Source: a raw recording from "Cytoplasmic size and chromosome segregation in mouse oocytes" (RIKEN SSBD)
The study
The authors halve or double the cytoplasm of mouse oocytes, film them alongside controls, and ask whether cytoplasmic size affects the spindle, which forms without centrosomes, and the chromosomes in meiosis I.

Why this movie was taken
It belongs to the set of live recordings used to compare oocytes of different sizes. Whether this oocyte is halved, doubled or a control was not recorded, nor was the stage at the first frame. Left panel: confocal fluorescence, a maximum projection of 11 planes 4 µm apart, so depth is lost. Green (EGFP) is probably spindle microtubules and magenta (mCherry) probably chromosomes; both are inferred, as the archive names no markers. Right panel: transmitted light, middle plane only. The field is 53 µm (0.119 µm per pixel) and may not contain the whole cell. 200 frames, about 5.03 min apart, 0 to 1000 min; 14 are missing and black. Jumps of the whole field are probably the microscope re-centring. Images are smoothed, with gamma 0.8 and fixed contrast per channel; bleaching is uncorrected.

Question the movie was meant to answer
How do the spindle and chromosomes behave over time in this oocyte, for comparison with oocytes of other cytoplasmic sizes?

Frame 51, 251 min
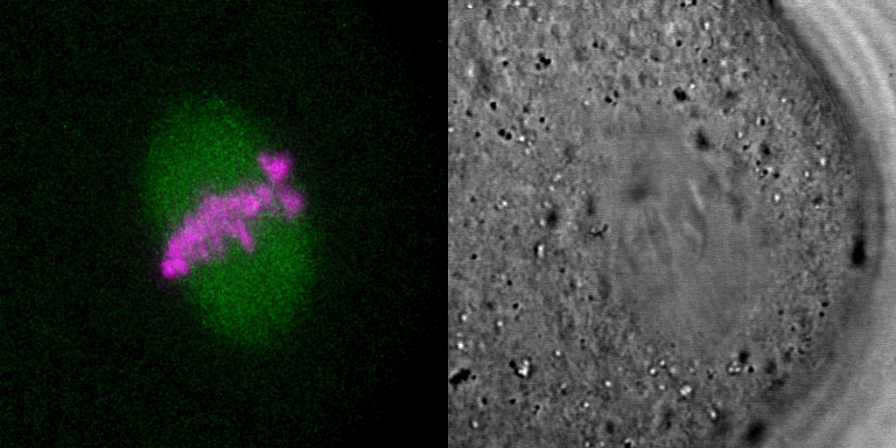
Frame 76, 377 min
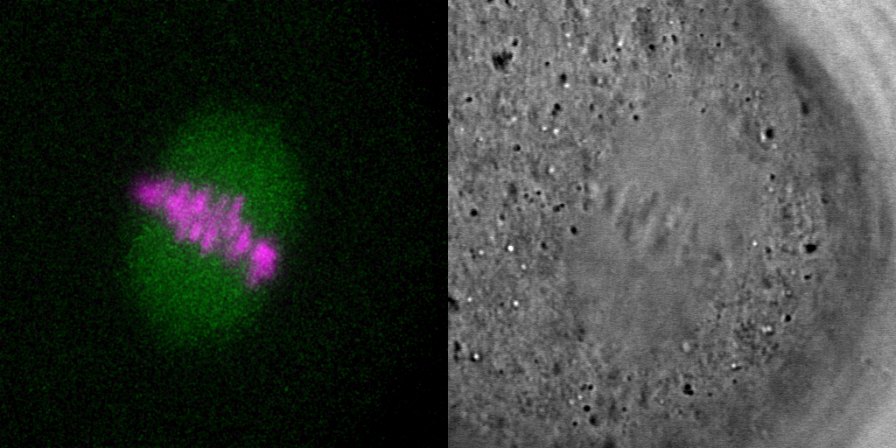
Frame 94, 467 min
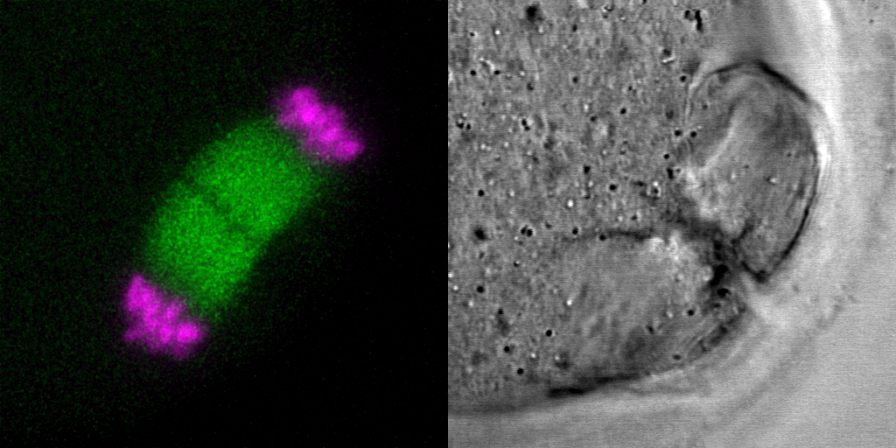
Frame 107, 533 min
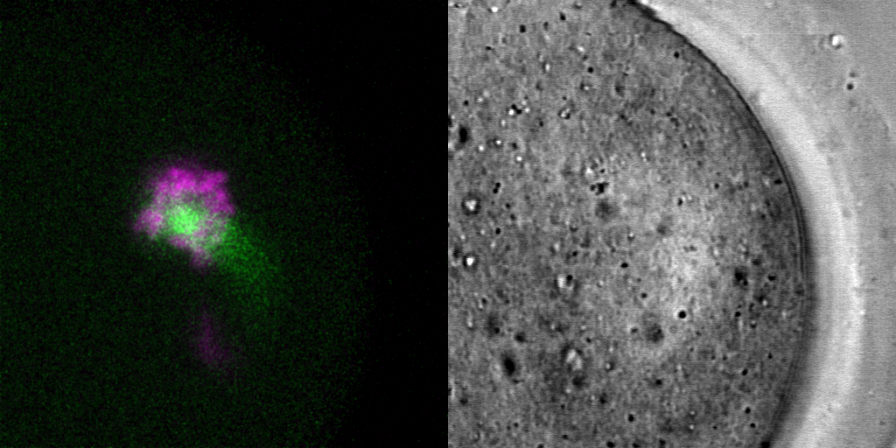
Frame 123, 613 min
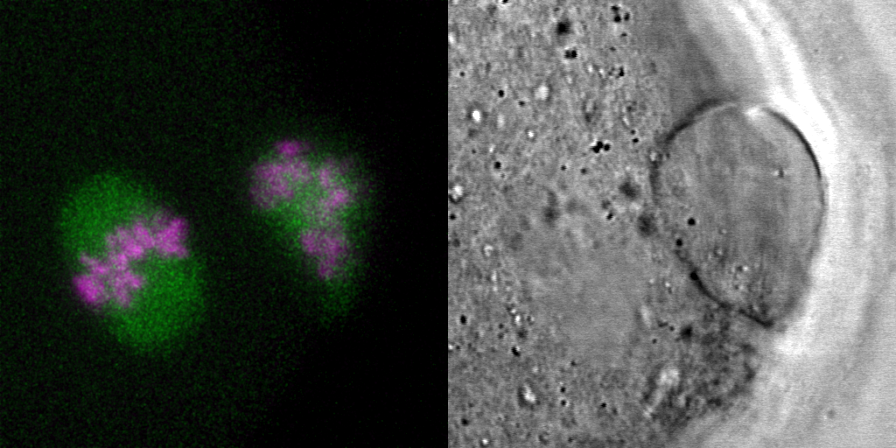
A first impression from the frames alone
Furrow reaches the spindle midzone almost as soon as the homologues separate. At 452 min the chromosomes are still one loose band and the visible cortex is smooth. My notes put the sets about 20 µm apart at 457 min with a furrow already at the midzone. By 467 min the sets are about 30 µm apart, and a deep one-sided cleft lies between two lobes. Anaphase movement and furrowing therefore share one or a few 5-min intervals. A spindle side already touching an actomyosin-rich cortex above or below the imaged plane could allow near-instant signalling from midzone to cortex (inference). A gap in acquisition would make the sequence look faster than it was.

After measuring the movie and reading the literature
Egg furrows early beside a sideways spindle
In this mouse egg the chromosomes separate and the cell surface folds in beside the middle of the spindle between two pictures five minutes apart, much as already published for spindles that divide lying roughly parallel to the cell surface.

The tests that would settle the cause could not be run: the cortex was not resolved in depth, no actin, myosin or RhoA was imaged, no perpendicular spindle divided in the opened movies, and real time stamps were missing. One test went against the explanation I prefer and is given below.

The observation itself holds. At 452 min the chromosomes form one band and the visible cortex is smooth. One frame later the sets are 19.8 µm apart and a cleft, on the outer side only, points at the middle of the spindle; by 467 min they are 29.7 µm apart. No frame from 82 to 107 is black or repeated. I first took texture correlation as evidence of continuity, but it does not fall reliably with longer intervals and cannot detect a pause.

Of three other movies, only L10 divides. There the cortex is merely flattened when the sets are 16.4 µm apart, and a full one-sided cleft is present one frame later at 27.8 µm. So separation and cleft share one interval in 1 of 2 oocytes; in both, the cleft appears within two intervals of the last single plate.

The best explanation is geometry. At the last frame before separation the spindle lies within 0-13 degrees of the nearest cell edge here and 6 degrees in L10, although here the angle was 26-30 degrees one frame earlier and varied before that. Wei and colleagues reported that non-perpendicular meiosis I spindles furrow about 10 min earlier than perpendicular ones and only at the near cortex (PMC6168559). Parallel meiosis II spindles also make a one-sided midzone furrow (PMC3179692).

Distance argues against a simple match. They give 7.1 µm from midzone to cortex for such spindles and 23.8 µm for perpendicular ones; I measure 19-21 µm here and about 13 µm in L10. My value comes from a projection outline, which overstates the nearest distance in depth, and the two measures may be defined differently. Rapid spindle movement at anaphase onset, known from PMC7341875, could also close the gap, but re-centring prevents measuring it.

The first reader's contact idea is therefore unsupported in the imaged plane and untested outside it. Projection could shorten the chromosome distances and hide nearer cortex; it could not create the cleft, which is in the single transmitted-light plane, and the 5-min sampling limits how finely the order is known. The source paper could not be opened, and its abstract does not mention furrow timing. The behaviour resembles published work, so interest is low.

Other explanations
1. Fast spindle movement towards the cortex after anaphase onset closes the gap before furrowing. For: 19-21 µm at frame 91 against a cleft apex 4 µm from the midpoint at frame 92; PMC7341875 reports an ~8-fold rise in spindle speed. Against: re-centring and one transmitted-light plane prevent separating spindle movement from ingression. Compatible with the main explanation; about 50% that it contributes.
2. Spindle side already at the cortex above or below the plane. Could reconcile the large in-plane distance; not testable; about 25% as a contributor.
3. Hidden pause between frames 91 and 92. No black or repeated frame; L10 moves at a similar pace (7.0 to 16.4 to 27.8 µm). Texture correlation cannot test it. About 7%.
4. Furrow began before anaphase. Smooth cortex in frame 91; in L10 flattening is seen only with separated sets. About 5%.
5. Lobes are only polar cortex bulging over each set, without a contractile furrow. A sharp cleft at the midzone argues against, but no contractile marker was imaged. About 10%.

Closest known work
Nearest: PMC6168559 (opened), mouse oocyte meiosis I. Non-perpendicular spindles furrow about 10 min earlier, during anaphase-1, unilaterally at the near cortex; midzone-to-cortex 7.1 µm against 23.8 µm for perpendicular. Same: division, one-sidedness, early timing, spindle orientation. Differs: the projected distance here is 19-21 µm (main) and 12.7-13.9 µm (L10). Left as new: nothing established; the large distance is an unresolved difference.
PMC7341875 (opened): spindle speed rises after anaphase onset and delays furrowing; slow Nampt-depleted spindles furrow unilaterally and deep.
PMC3179692 (opened in passages): meiosis II, parallel spindle, unilateral midzone furrow, then rotation.
PMC8448345 (opened in passages): meiosis II, RhoA-dependent ingression drives spindle rotation.

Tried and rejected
Black or repeated frame at the transition: none. Texture correlation as a test for a pause: no power, so the a check correlations are dropped. Lobe chord as evidence for a parallel spindle: circular, since the lobes form over the spindle; replaced by cell-edge tangents before separation. Anaphase onset at frame 91 from the broader plate: within the metaphase range. Spindle constriction in frame 92: width 14.3 µm at the midzone against 14.4 and 15.0 µm, so none. Transmitted-light minimum as cortex position in the main movie: jumps between 15 and 32 µm, replaced by the fluorescence outline. Fall in separation from 31.2 to 4.7 µm by frame 106: re-approach and rotation towards the viewer look the same in projection.

